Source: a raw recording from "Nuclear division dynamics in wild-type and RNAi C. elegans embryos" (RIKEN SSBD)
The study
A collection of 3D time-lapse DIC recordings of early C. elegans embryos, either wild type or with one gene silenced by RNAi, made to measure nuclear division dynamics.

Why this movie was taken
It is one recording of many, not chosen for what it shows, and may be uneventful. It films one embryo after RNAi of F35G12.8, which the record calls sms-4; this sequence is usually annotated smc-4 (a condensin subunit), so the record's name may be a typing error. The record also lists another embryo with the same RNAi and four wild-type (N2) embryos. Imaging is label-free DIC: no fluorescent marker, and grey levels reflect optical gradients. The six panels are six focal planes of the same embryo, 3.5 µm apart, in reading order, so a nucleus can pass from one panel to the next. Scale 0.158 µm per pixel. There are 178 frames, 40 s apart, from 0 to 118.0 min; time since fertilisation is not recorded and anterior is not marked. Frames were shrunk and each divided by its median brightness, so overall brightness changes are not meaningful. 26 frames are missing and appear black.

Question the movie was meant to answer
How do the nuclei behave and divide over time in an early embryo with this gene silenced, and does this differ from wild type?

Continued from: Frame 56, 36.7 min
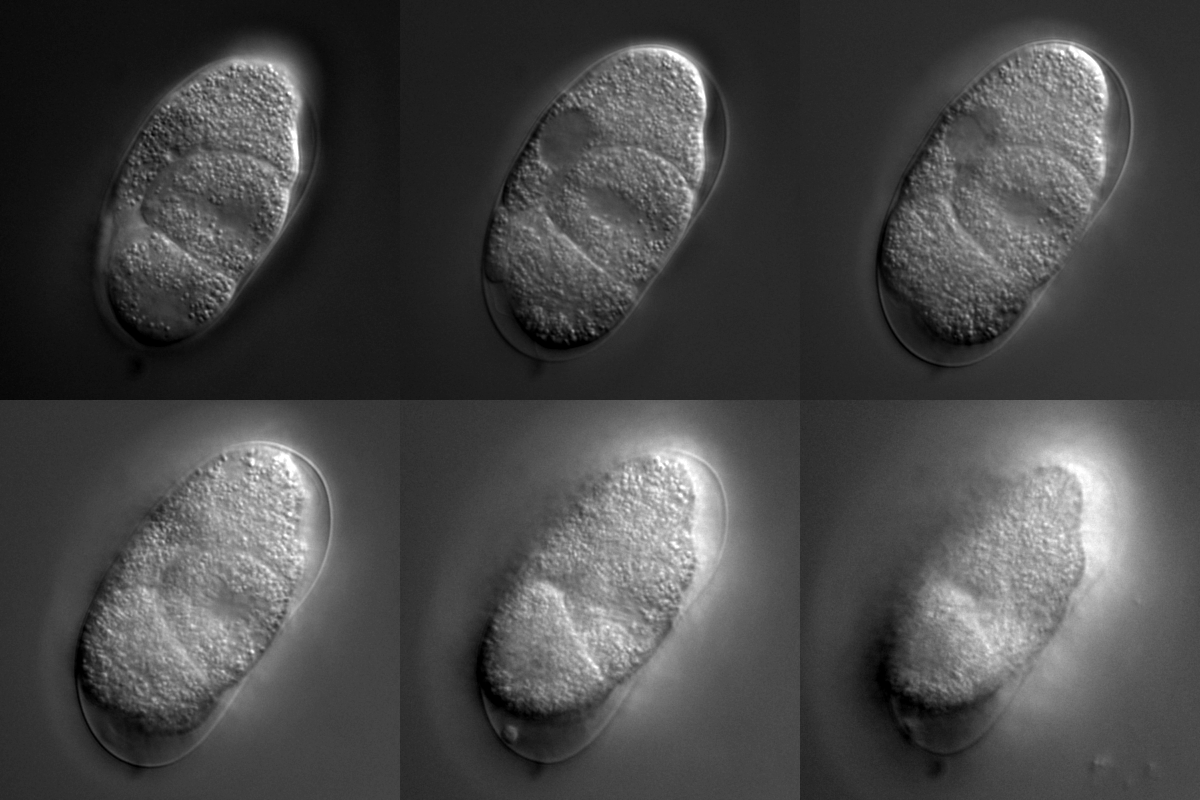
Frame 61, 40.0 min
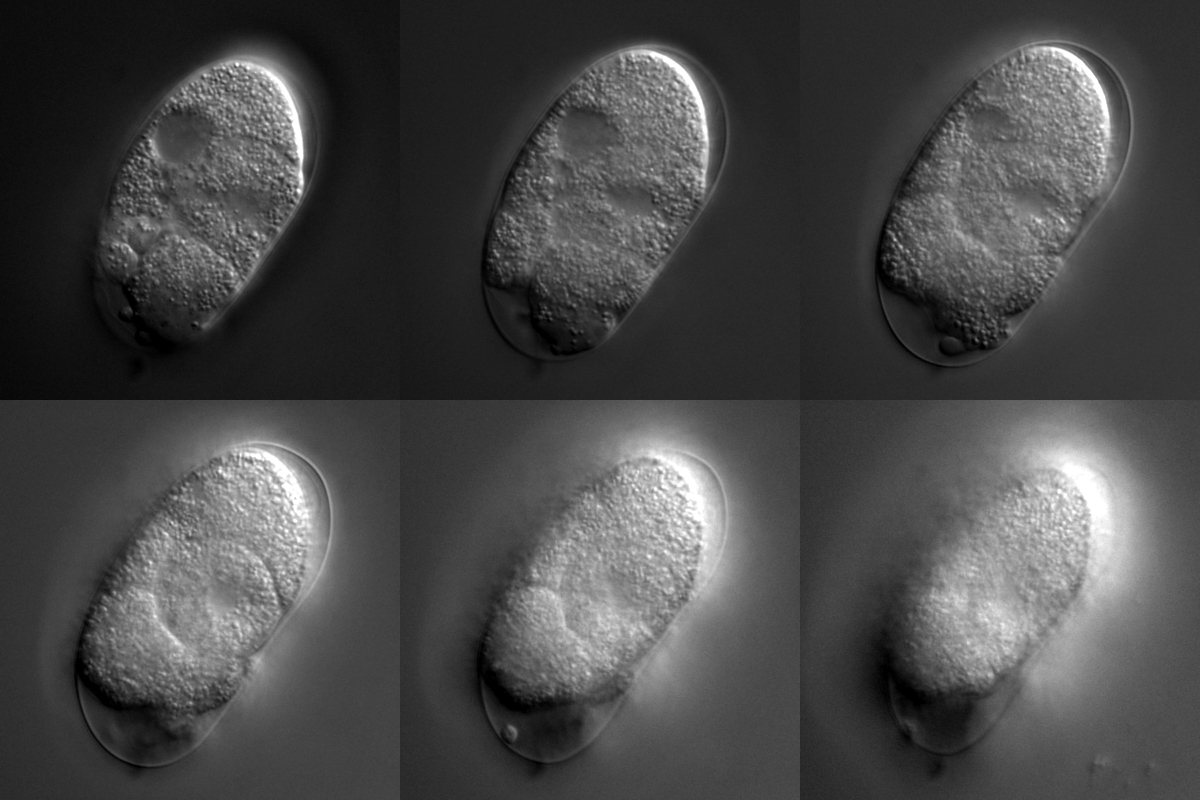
ABa has probably begun cytokinesis, with its two halves separating in depth. Its anterior surface, smooth at 36.7 min, is notched in the upper mid-planes by 38.0 min. The indentation then deepens, setting a narrow lobe at the anterior tip apart from a broader mass reaching into the deeper planes. A complete boundary between them is not resolved, so part of this could still be rolling. Small granule-poor protrusions grow on the flank from 37.3 min and appear at the tip by 40.0 min, probably blebs raised by cortical contraction.

ABp's contact with the posterior cytoplasm fades from the upper planes by 40.0 min, while a curved edge sharpens deeper down. ABp has therefore probably shifted or elongated in depth; its division is unconfirmed.

The posterior region's nucleus rises into the uppermost plane, still smooth and intact. The P1 lineage thus still lags ABa, as in wild type. No second nucleus is resolved there, leaving P1 furrow regression possible.

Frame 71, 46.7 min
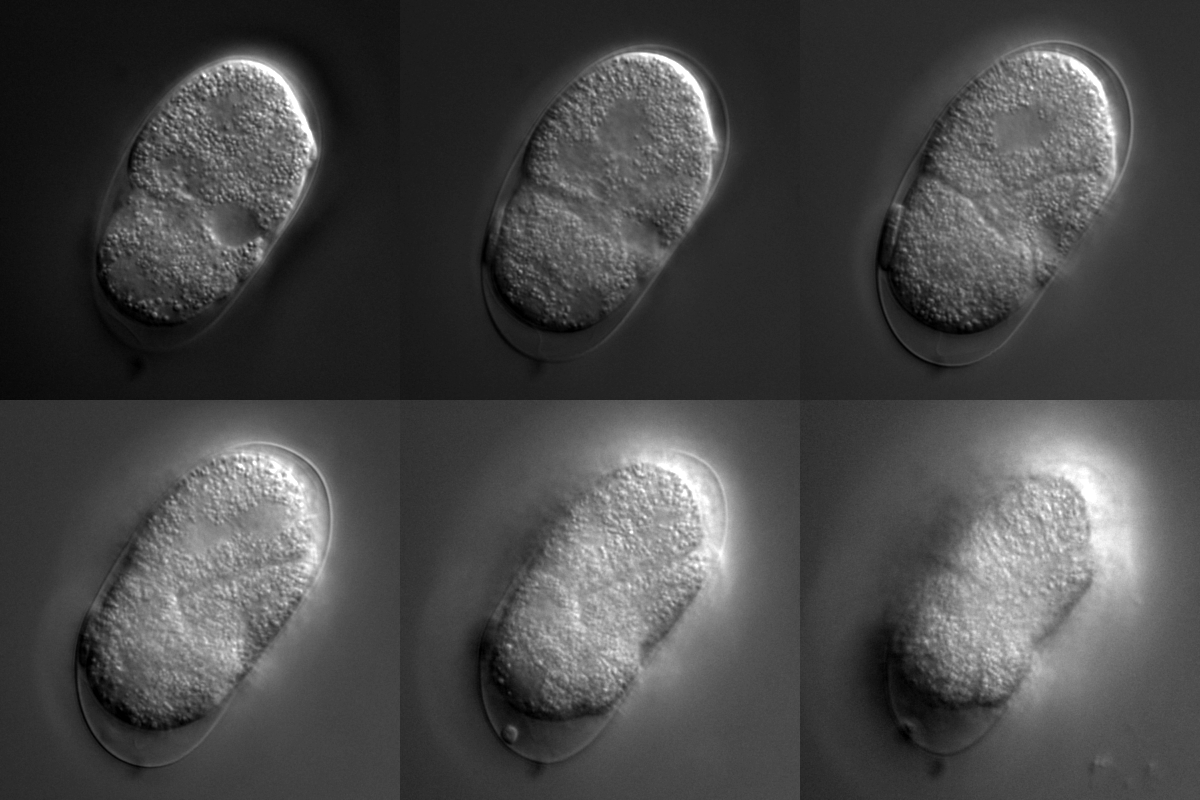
The nuclear cycle continues while the AB-lineage cells round up, but ABa's division has probably failed. A boundary crosses the anterior mass in the uppermost plane at 41.3–43.3 min, so the furrow had cut well in. It is faint at 44.0 min and gone at 44.7 min, as the lobes and blebs flatten into a broad, smooth mass that is still undivided at 46.7 min. Furrow regression explains this better than rolling, because no boundary reappears deeper. Chromatin trapped in a furrow can make it regress, but no bridge is resolved.

The middle cell, ABp, comes up into the upper planes at 43.3 min. Within its diffuse clear area a compact nucleus sharpens from 44.7 min, close to the contact with the anterior cell. It has probably left mitosis, yet no lasting furrow divides it and no sister nucleus is resolved.

The posterior region's smooth nucleus loses its outline between 41.3 and 43.3 min, leaving a broad granule-poor area across the mid-planes. This fits envelope breakdown and spindle assembly, still behind the AB cells. No furrow follows yet.

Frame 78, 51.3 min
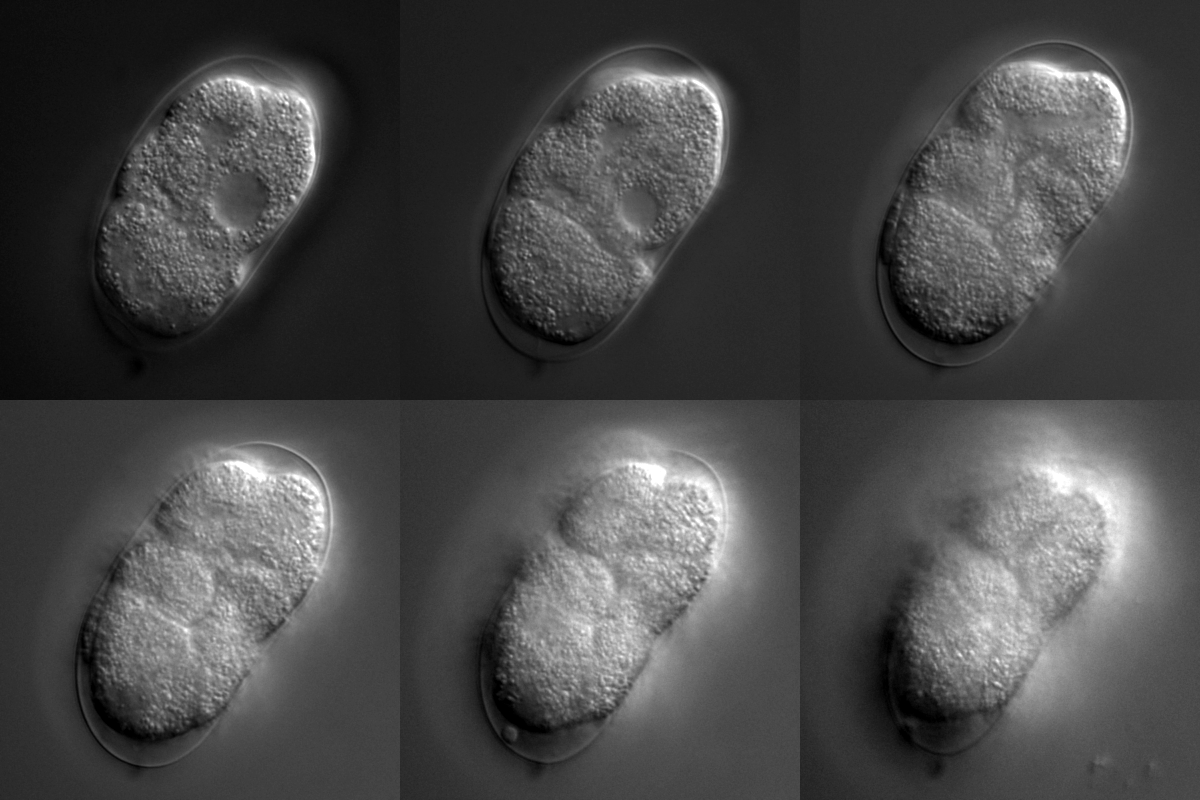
The posterior region has probably entered anaphase and begun cytokinesis. At 47.3 min it holds two granule-poor areas in neighbouring planes, one near the posterior end and one on the flank beside the anterior cell; the posterior area stretches crosswise by 49.3–50.0 min. The posterior surface then flattens and is notched by 51.3 min, while a second indentation cuts into the flank and a rounded cell stands out in the mid and deeper planes, meeting its neighbours at a three-way junction.

Two indentations in different directions could mean EMS and P2 were always separate and are dividing close together. They could equally come from a multipolar division of a regressed, binucleate P1, or partly from rolling.

The middle cell's nucleus moves away from its contact with the anterior cell and becomes larger and rounder, fitting interphase growth and centring. Any tether at that contact is therefore not permanent. No nucleus is resolved in the anterior cell; unequal chromatin inheritance remains only one possibility.

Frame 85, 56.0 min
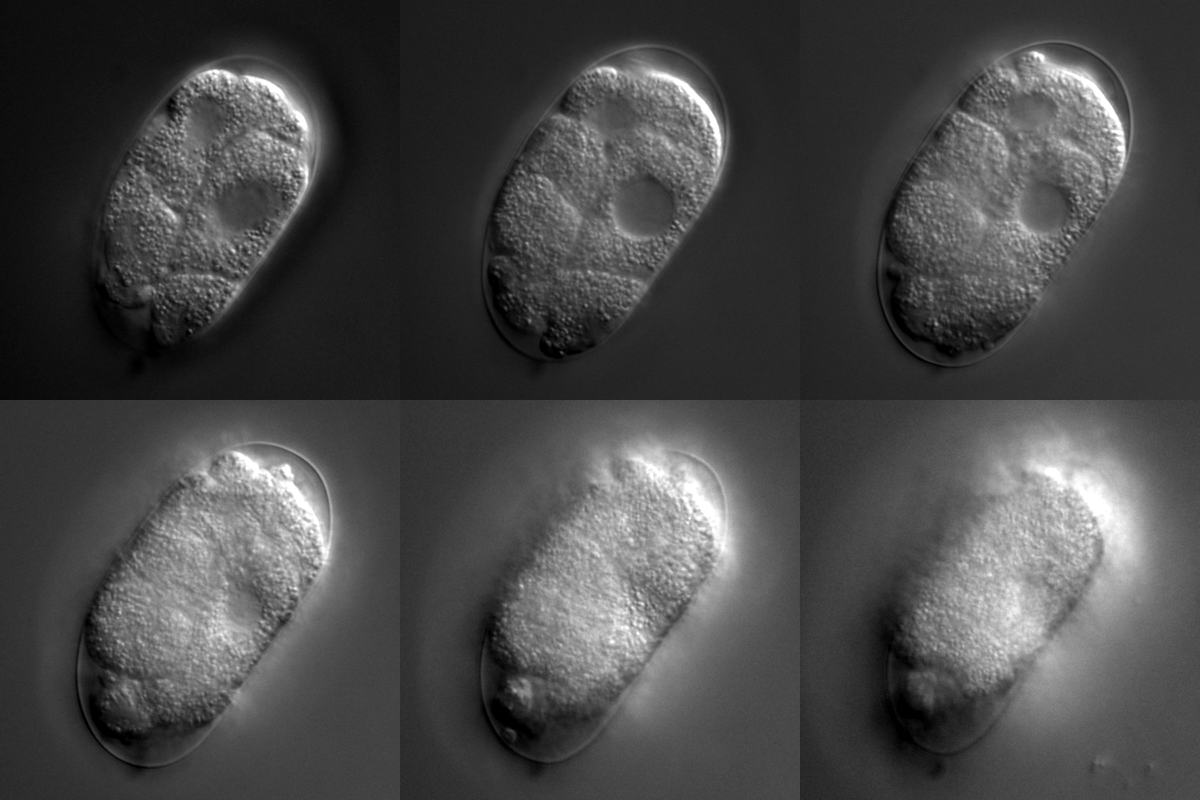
The P1-derived region is completing one cytokinesis and rebuilding a nucleus, while the anterior, ABa-derived cell starts another. The rounded flank cell, wedged between the anterior and posterior cells, has a clear boundary by 52.7 min. Small lobes around the posterior end by 54.0 min are probably contractile blebs. In the remaining posterior cell a diffuse clear area resolves into a compact nucleus between 54.0 and 56.0 min. No nucleus is resolved in the flank cell, so one daughter may have received little chromatin, although depth could hide it.

At the anterior end, under the polar body, clefts open by 54.0 min and deepen to 56.0 min, parting an upper from a lower lobe. From 54.7 min an oblique boundary sets the lower lobe off from the middle cell and extends across the upper planes. ABa is therefore attempting to divide again after its first furrow was lost.

The middle cell's nucleus grows, its largest profile rising from about 42 to 55 µm², and reaches deeper planes, consistent with interphase import. It looks much larger than the posterior nucleus; unequal chromatin inheritance could explain this, but so could the posterior one's later reassembly. A curved boundary separates these two cells by 56.0 min.

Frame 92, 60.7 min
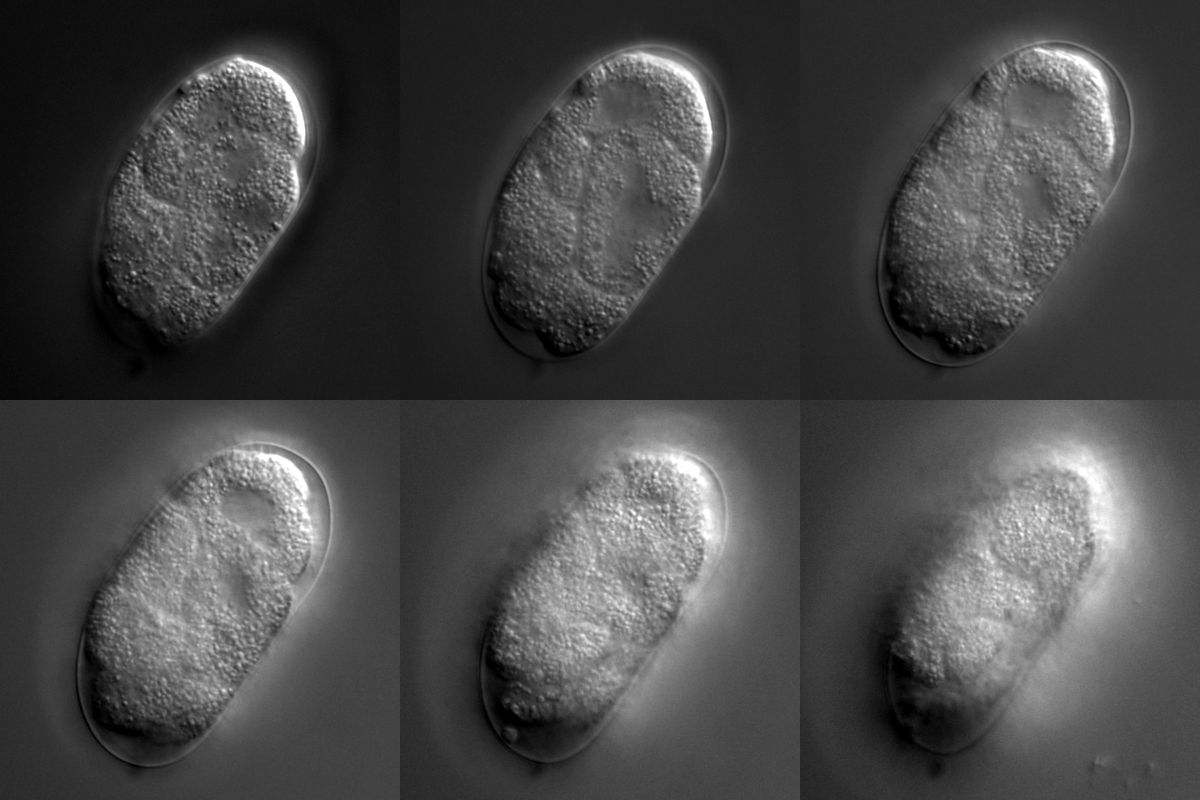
The middle AB-lineage cell has entered another mitosis. Its large round nucleus softens at 57.3 min and loses its outline by 58.7 min, fitting envelope breakdown. The granule-poor area that remains then stretches along the egg's long axis, and the cell elongates within a sharper boundary, as expected when a spindle forms and cortical tension rises. The cleft between it and the posterior cell deepens, but no furrow crosses the middle cell, so anaphase is unconfirmed.

The posterior cell's clear area broadens over several planes and becomes angular. Its nucleus could be swelling, or already breaking down as a spindle forms.

The anterior clefts smooth out and the oblique boundary bends around the middle cell, probably as contractility relaxes and its neighbour pushes back. A faint oval in the deepest planes near the anterior lobes could be a re-forming nucleus.

Only about five cell profiles are evident: two anterior lobes, the flank cell, the middle cell and the posterior cell. An N2 embryo imaged the same way has at least eight outlined nuclei by this time. Together with the unusually large middle nucleus, this favours earlier failed cleavage and polyploidy, though deep or overlapping cells could be missed.

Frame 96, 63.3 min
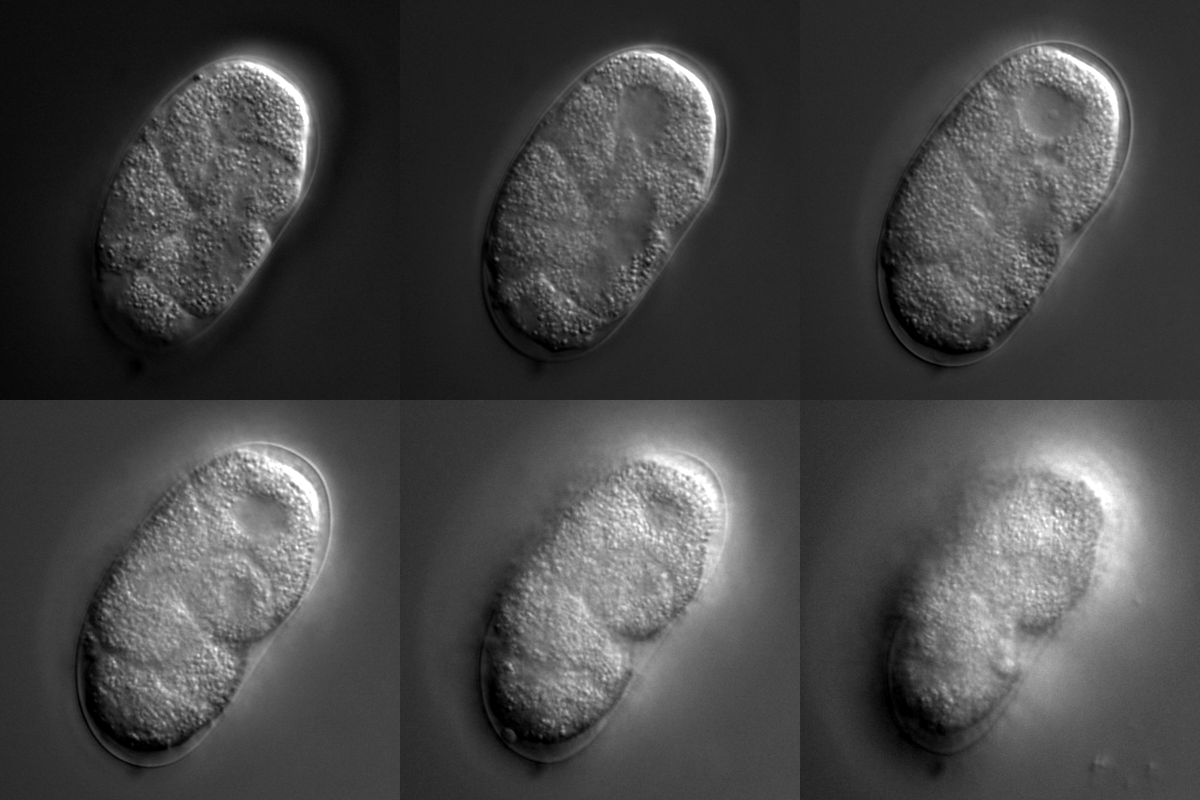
The middle AB-lineage cell has probably gone through anaphase and begun cytokinesis. The flank indents only slightly at 62.0 min, but by 63.3 min a sharp notch runs through several planes, deepest in the lower ones. On the posterior side of the notch, a rounded cell with a clear curved margin has emerged in the deeper planes since 62.0 min. On its anterior side, a second granule-poor area lies in the upper planes. This suggests a spindle tilted in depth, separating a posterior-deep daughter from an anterior-upper one. No complete boundary between them is resolved, so rolling of already separate cells could contribute, and this furrow could still regress.

The posterior cell's angular clear area rounds into a large, sharply outlined nucleus containing a small central body, possibly a nucleolus. That favours interphase growth over the envelope breakdown I considered earlier. Its large size also weakens the case that the middle nucleus was larger because of ploidy; timing may explain much of that difference.

Neither daughter of the middle cell shows an outlined nucleus yet, so chromatin segregation remains unreadable.

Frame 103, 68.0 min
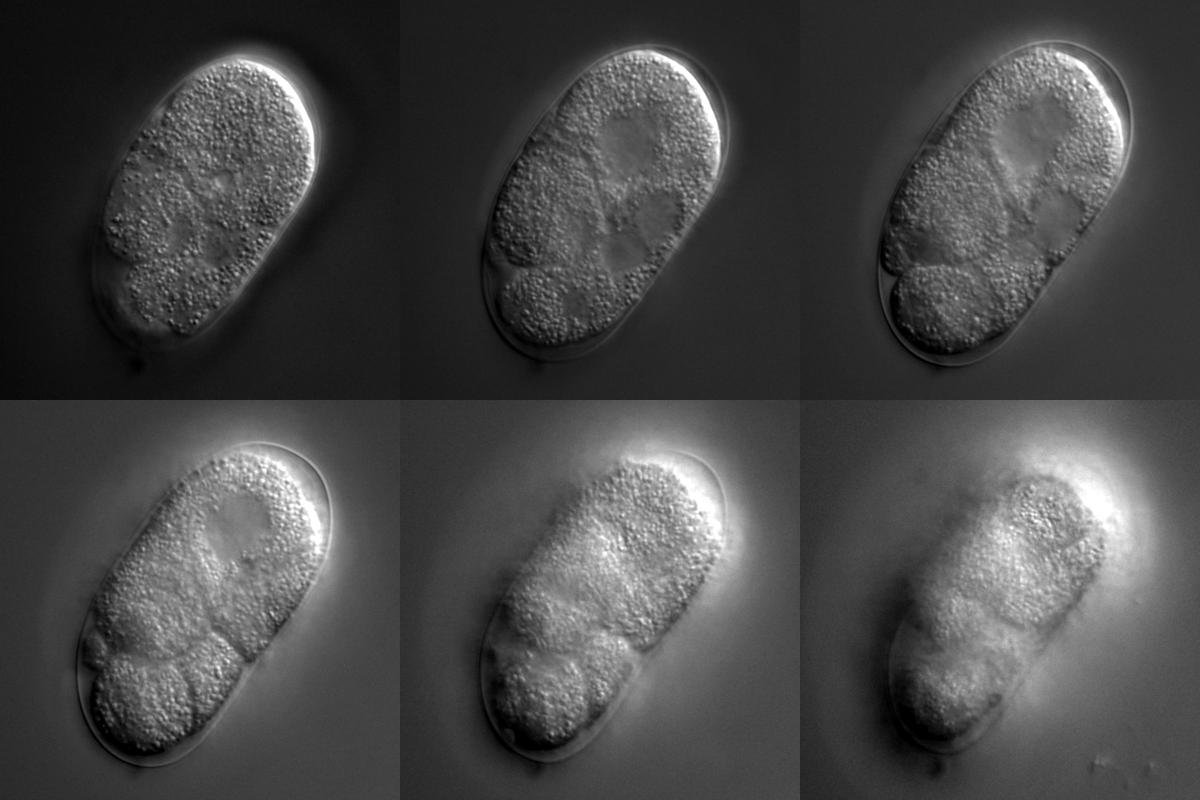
The middle AB-lineage cell has left mitosis and is rebuilding two nuclei right at its cleavage plane. Granule-poor areas beside the flank cleft round up by 65.3 min and are outlined by 67.3 min. At 68.0 min two nuclei of similar size lie against each other, one on the anterior and one on the posterior side of the cleft. They are therefore probably sisters, held at the plane of division just as the AB and P1 nuclei were in the two-cell embryo. Bridged chromatin would do this, though no strand is resolved.

The cleft is deepest around 64.0 min, about 5 µm, and shallower by 68.0 min. A boundary still separates the rounded deep daughter from the posterior cell at 65.3 min. By 67.3 min it can no longer be followed, so the posterior sister nucleus may now share cytoplasm with the large posterior nucleus; tilted contacts could also hide a membrane.

The posterior nucleus enlarges in interphase, its largest profile rising from about 44 to 70 µm², and moves from the tip toward the cell centre. Anteriorly, the lobes' boundary sharpens and an oblique one divides their deeper part, so these cleavages appear to hold for now. A small clear area there may be a re-forming nucleus.

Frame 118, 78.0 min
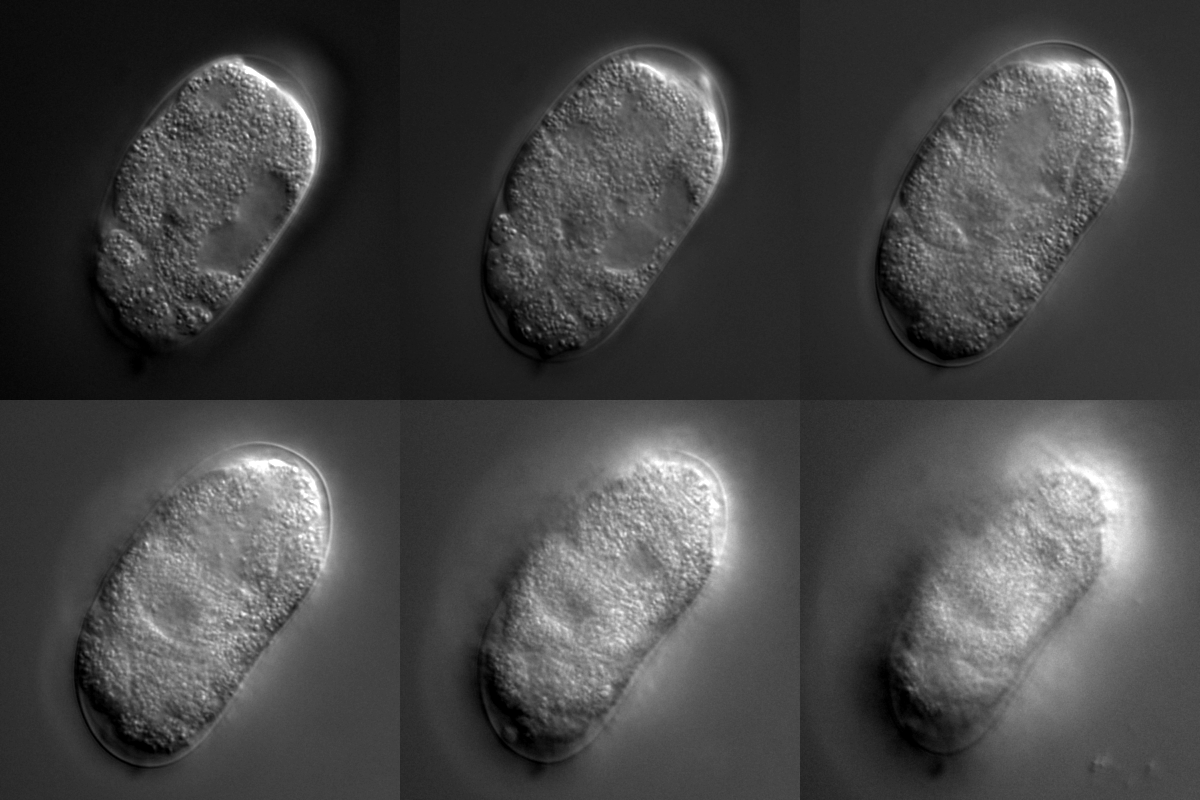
The middle cell's cleavage fails, and its two sister nuclei end up in one cytoplasm. Through 74.7 min they sit on either side of the flank cleft without moving apart. The cleft then shallows from about 3 µm at 72.7 min to 1 µm at 75.3 min and is gone by 76.0 min, and the nuclei close together into one bean-shaped clear body by 76.7–78.0 min. Furrow regression with the nuclei still tethered explains this sequence, and trapped chromatin is the likely but unseen cause.

The posterior cell has entered mitosis and is starting anaphase or cytokinesis. Its very large nucleus loses its crisp outline by about 73–75 min, consistent with envelope breakdown. By 78.0 min granule-poor zones lie near the posterior tip and deeper inside, while the posterior surface becomes angular and pulls away from the shell. The zones could be spindle poles or asters, and more than two would suggest a multipolar spindle, but their number is unclear. No furrow is complete.

Anterior cells bleb vigorously between 71 and 77 min, then many of their boundaries fade, so the anterior cleavages are less secure than they looked. Nuclear cycling continues while cell partitioning fails, as expected, but not proven, after condensin loss.

